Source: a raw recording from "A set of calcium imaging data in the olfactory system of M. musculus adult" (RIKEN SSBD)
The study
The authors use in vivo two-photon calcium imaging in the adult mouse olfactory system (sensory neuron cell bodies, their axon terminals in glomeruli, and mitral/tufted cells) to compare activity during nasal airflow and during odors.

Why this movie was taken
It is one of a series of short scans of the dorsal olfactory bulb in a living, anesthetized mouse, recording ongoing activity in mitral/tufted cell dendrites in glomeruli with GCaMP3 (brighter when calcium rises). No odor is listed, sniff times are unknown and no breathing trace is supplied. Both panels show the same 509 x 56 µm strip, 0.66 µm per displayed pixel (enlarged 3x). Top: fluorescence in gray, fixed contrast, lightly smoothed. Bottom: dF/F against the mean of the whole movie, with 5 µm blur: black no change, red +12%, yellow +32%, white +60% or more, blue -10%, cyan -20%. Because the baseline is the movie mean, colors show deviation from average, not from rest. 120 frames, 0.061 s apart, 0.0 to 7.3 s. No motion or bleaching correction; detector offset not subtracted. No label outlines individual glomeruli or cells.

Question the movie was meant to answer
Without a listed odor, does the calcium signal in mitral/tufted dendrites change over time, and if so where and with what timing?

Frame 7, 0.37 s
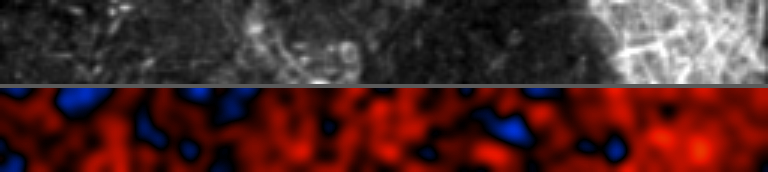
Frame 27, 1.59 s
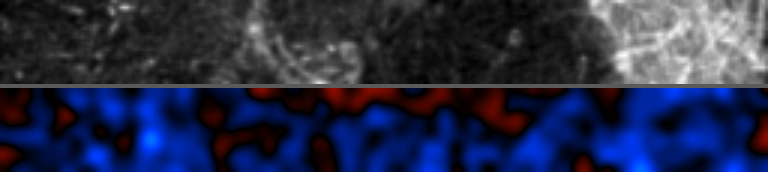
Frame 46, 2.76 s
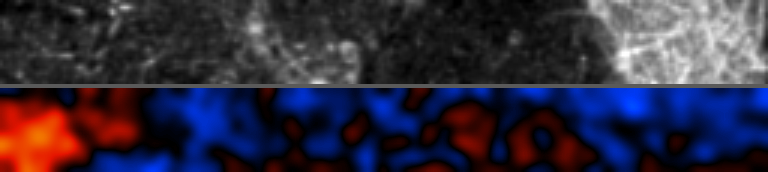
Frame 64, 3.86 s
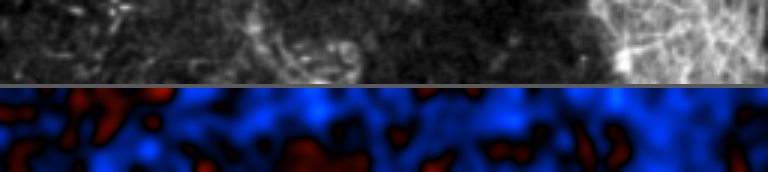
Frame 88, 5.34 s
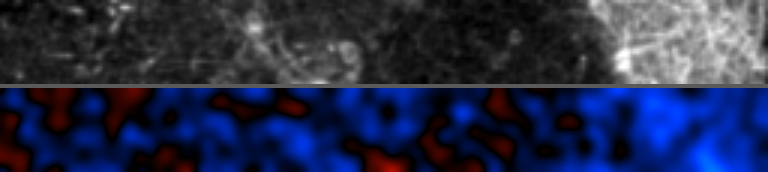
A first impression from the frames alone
Large, recurring local calcium transient in sparse neuropil. Seen: about 50 µm of neuropil goes from near average to about 13-15% above within about 0.1 s, with a core near 20%, then decays over about 0.3 s while the dense tuft is near a trough. A smaller rise occurs in the same place near 3.68 s, and others follow at 5.58 and 6.01 s. Inference: the fast onset, slow decay and fixed location fit a burst in a few tufts of one glomerulus, possibly with external tufted cells. Its amplitude exceeds any single cycle of the dense tuft, although out-of-focus background makes amplitudes hard to compare. The scan cuts the patch off, so its source could lie outside.

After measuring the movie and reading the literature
A smell-relay patch with sporadic calcium bursts
With no odor listed, one roughly 50-micrometre patch of an anesthetized mouse's olfactory bulb brightened abruptly once and less strongly three more times in seven seconds, and the four onsets did not share the tight timing of the breathing-like rhythm seen in a neighboring region.

No breathing trace, structural channel, wider view or repeat of this patch exists, so what causes the event cannot be tested here. What follows is one patch, one large event and three smaller ones.

The main event is real in the movie. The patch mean goes from +1.4% to +12.0% in two frames, peaks at 2.82 s and decays with a 0.2 s constant, against noise of about 1.2%. It covers at least 2,100 µm2 and fades out near 60 µm from the left edge. Rises at 3.68, 5.6 and 6.0 s share its place, best at 5.6 s (map correlation 0.88). Brightening follows the fine resting pattern of the patch (r = 0.51), not of a neighbor (0.04), so labeled processes in the plane take part. The patch acts as a unit even in 67 quiet frames. Lateral motion, saturation and frame repeats do not explain it.

Two of the reader's statements need correction. The dense tuft is at a trough only at the onset. And the event exceeds a tuft cycle only in percent; in absolute light the tuft changes about 2.5 times more per cycle.

The tuft swings at 2.68 Hz with 82% of its power near that rhythm, the patch with 24%. Four patch onsets are more scattered in tuft phase (R = 0.28) than any of 20,000 draws from the tuft itself. This excludes tight locking but does not show independence: two of the four onsets nearly agree, and uniform timing fits no better than untested loose locking. A strip just to the right rose about 0.2 s before the main event, and the patch correlates at about 0.5 with a region 150-200 µm away. The patch is therefore distinct but not isolated.

The best explanation is sporadic co-activation of dendrites in one weakly driven glomerulus (65%); an occasional large sniff response is the main rival (20%). 'One glomerulus' is inferred; external tufted cells are a guess. A similar domain appears in 1 of 3 other movies.

Known biology covers the parts: uneven sniff-locking of mitral and tufted cells under anesthesia (the nearest paper), spontaneous mitral bursts in slices, glomerulus-specific ongoing calcium in awake mice. The probable source paper could not be read. I score a new case of a known kind. The test is minutes of wider imaging with respiration, naris closure and glutamate block.

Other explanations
(a) Occasional large sniff-driven response (ambient odor, larger breath): about 20%. For: weak cycle in the tuft rhythm between events (about -1.8 to +0.4%); two of four onsets at similar phase; the neighbor's onsets also bunch loosely (R = 0.67, N = 6). Against: the largest onset (-2.66 rad) and the last (1.46) do not fit that phase; the tuft cycle was not enlarged at the first event. The tuft is only a proxy for breathing.
(b) Out-of-focus light from an active structure beside or below, including the adjacent strip that rose 0.2 s earlier: about 10%. For: edge position, smooth envelope. Against: fine-structure match. Both can contribute.
(c) Motion, focus, blood flow or laser: about 5%. Against: sub-pixel lateral shift, strict locality, 0.1 s onset. Axial motion and vessel change cannot be tested without a structural channel.

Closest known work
Nearest opened: PMC7378796, two-photon GCaMP6f, anesthetized and awake; under anesthesia 67.5% of tufted but 17.8% of mitral cells lock to sniffs. Same: strong and weak sniff coupling in ongoing activity. Differs: inhalation-averaged somata; the passages read do not describe single glomerulus-sized events.
PMC5776129 (opened): spontaneous long-lasting depolarizations with bursts in slice mitral cells, needing an apical dendrite. Same: sporadic bursts without stimulus. Differs: slice, single cells, decay about 1.1 s.
PMC13116878 (opened): glomerulus-specific resting calcium in awake mice, fluctuating (its Figure S3, not seen), mostly lowered by anesthesia. Differs: awake, mixed neurons, slow sensor.
PMC3610170 (opened): mitral/tufted population activity follows breathing without odor. PMC5179112 (opened): spontaneous breathing-related bursts, electrical. PMC6597857 (opened): clean-air inhalation responses in 9.5% of superficial tufted and 0% of mitral cells tested.
Not opened: Carlson 2000 (PMC6772924) and Hayar 2004 (a guessed id).
Left as new, at most: one in vivo patch with four local dendritic events whose onsets are not tightly sniff-phased.

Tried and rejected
Lateral motion, saturation, repeated or pairwise-blended frames: rejected. 0.0 s rise as an event: rejected, strip-wide. Movies 79 and 80 as one field: no consistent offset. Tight sniff-locking as in the tuft: rejected for these four onsets, but uniform timing is not shown. The reader's amplitude claim reverses in absolute light. 'Unusual size': rejected; sniff-locked units in movies 53 and 80 reach 14.4% and 13.6%. My earlier statement that tuft changes are about four times larger used its whole-movie range; per cycle it is about 2.5 times.
Processing of the movie: the blur widens the patch and softens its edge (5 µm against 57 µm, so it cannot create it); the movie-mean baseline shifts values but not rise or decay order; the record says narrow strips run at about 28 Hz while this movie has 0.061 s steps, so frames may have been averaged or skipped and absolute rates, including 2.68 Hz, depend on the stated interval. These steps could distort but not produce a one-patch transient. Seven seconds is a short excerpt.

